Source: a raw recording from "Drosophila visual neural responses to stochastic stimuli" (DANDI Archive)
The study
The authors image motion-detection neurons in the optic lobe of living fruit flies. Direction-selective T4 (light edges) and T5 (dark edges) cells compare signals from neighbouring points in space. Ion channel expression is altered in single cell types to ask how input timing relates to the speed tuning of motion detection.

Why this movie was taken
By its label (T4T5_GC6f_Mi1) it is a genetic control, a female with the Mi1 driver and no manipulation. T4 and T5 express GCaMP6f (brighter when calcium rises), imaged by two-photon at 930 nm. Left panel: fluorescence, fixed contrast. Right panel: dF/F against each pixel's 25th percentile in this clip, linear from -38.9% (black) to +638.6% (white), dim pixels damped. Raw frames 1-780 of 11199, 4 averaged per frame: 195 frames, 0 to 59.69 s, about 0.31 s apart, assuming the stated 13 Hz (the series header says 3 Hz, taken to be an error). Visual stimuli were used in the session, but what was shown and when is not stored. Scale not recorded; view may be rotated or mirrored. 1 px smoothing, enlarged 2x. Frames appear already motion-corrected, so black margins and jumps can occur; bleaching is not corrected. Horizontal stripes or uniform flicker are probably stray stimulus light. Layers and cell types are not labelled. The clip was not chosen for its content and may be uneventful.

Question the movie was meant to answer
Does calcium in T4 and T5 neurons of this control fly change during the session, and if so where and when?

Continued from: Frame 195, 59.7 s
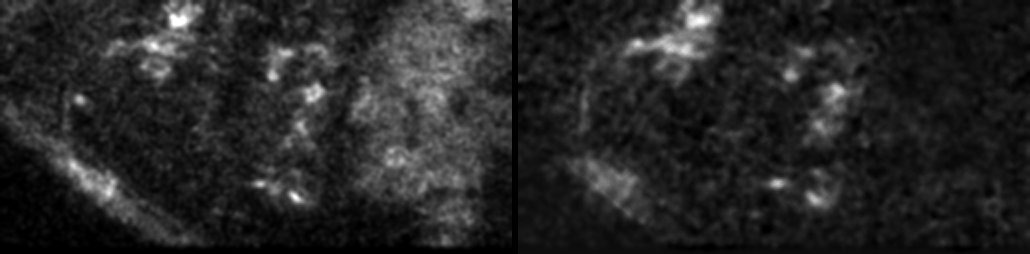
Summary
T4 and T5 neurons compare inputs from neighbouring points in space and, from other work, send direction-tuned signals to lobula plate layers. GCaMP6f shows these cells resting at low calcium, interrupted by five local responses: about 7.5-15 s (after weak flickers from the start), 21-25 s, 29-36 s, 45-50 s, and from 55 s until the clip ends. Calcium rises in small groups of fibres and compact spots, probably axons and terminals of neighbouring columns, often within a second. It advanced along the bands in the first, second and fifth responses. The third built up in place and then ran mainly the opposite way, and the fourth ran the opposite way throughout. Moving edges crossing successive columns could produce such sequences. A margin strip, probably dendritic, joined the first, third and fifth responses, with curving fibres leading toward the outer band; in the first and fifth it filled from its lower to its upper end in step with the bands. The second and fourth used fibres that come from outside the view. When each of the first four responses ended, most processes returned near baseline within a few seconds, probably through pumps and exchangers, so the changes were reversible.

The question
The movie answers the question largely. Calcium clearly changes: dF/F is near noise at 15-20 and 38-44 s, but strong in the middle-band terminals and their joining fibres at 32.3 s. At 12.6 s the outer band's far end is by far the brightest site, and at 59.7 s the strip, outer band and middle band are active together. The broad region stays mostly quiet, so neither stray light nor a whole-tissue shift explains these local rises, although small tissue shifts may affect weak ones. Four other unmanipulated control flies in this dataset respond at nearly the same times, so a shared stimulus sequence, rather than spontaneous activity, very probably drives the responses. The movie cannot say whether T4 or T5 responded, in which layer, or to what stimulus, and control flies alone say nothing about how the manipulations change speed tuning.

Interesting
First, the responses peak about 12 s apart (10.8, 23.4, 34.2, 46.8 and 58.8 s) and seem to combine two alternations. The strip pathway joins every other response, and the direction of travel is forward in the first two, mainly reversed in the next two, and forward again. This would fit edges of two polarities, each shown in two directions, with T4 carrying one polarity and T5 the other. In the other control flies the first and third responses are mostly larger than the second and fourth, and in two of them the first and third run in clearly opposite directions. I am fairly sure of the timing, which assumes 13 Hz, and moderately sure of the directions; the polarity idea is a guess. The stimulus logs, or edges of known polarity and direction, would test it.

Second, the outer band behaves as two halves: the outer one responds strongly to forward waves, the inner one most clearly to reversed waves. From other work, lobula plate layers 1 and 2 prefer opposite horizontal directions (PMC5582866), so these may be those layers. I am moderately sure of the difference and unsure of the layers. Layer markers and single-direction stimuli would settle it, and sparse labelling of single cells would show which dendrites feed which half.

Third, the broad region is probably the cortex holding T4/T5 cell bodies. One round site there rose to about 70% dF/F by 23.4 s and took some 7 s to decay, while terminals cleared in about one. Somata may receive weak calcium signals and remove them slowly. I am fairly sure of the slow time course and moderately sure of the identity. A nuclear marker with the same indicator would separate these.

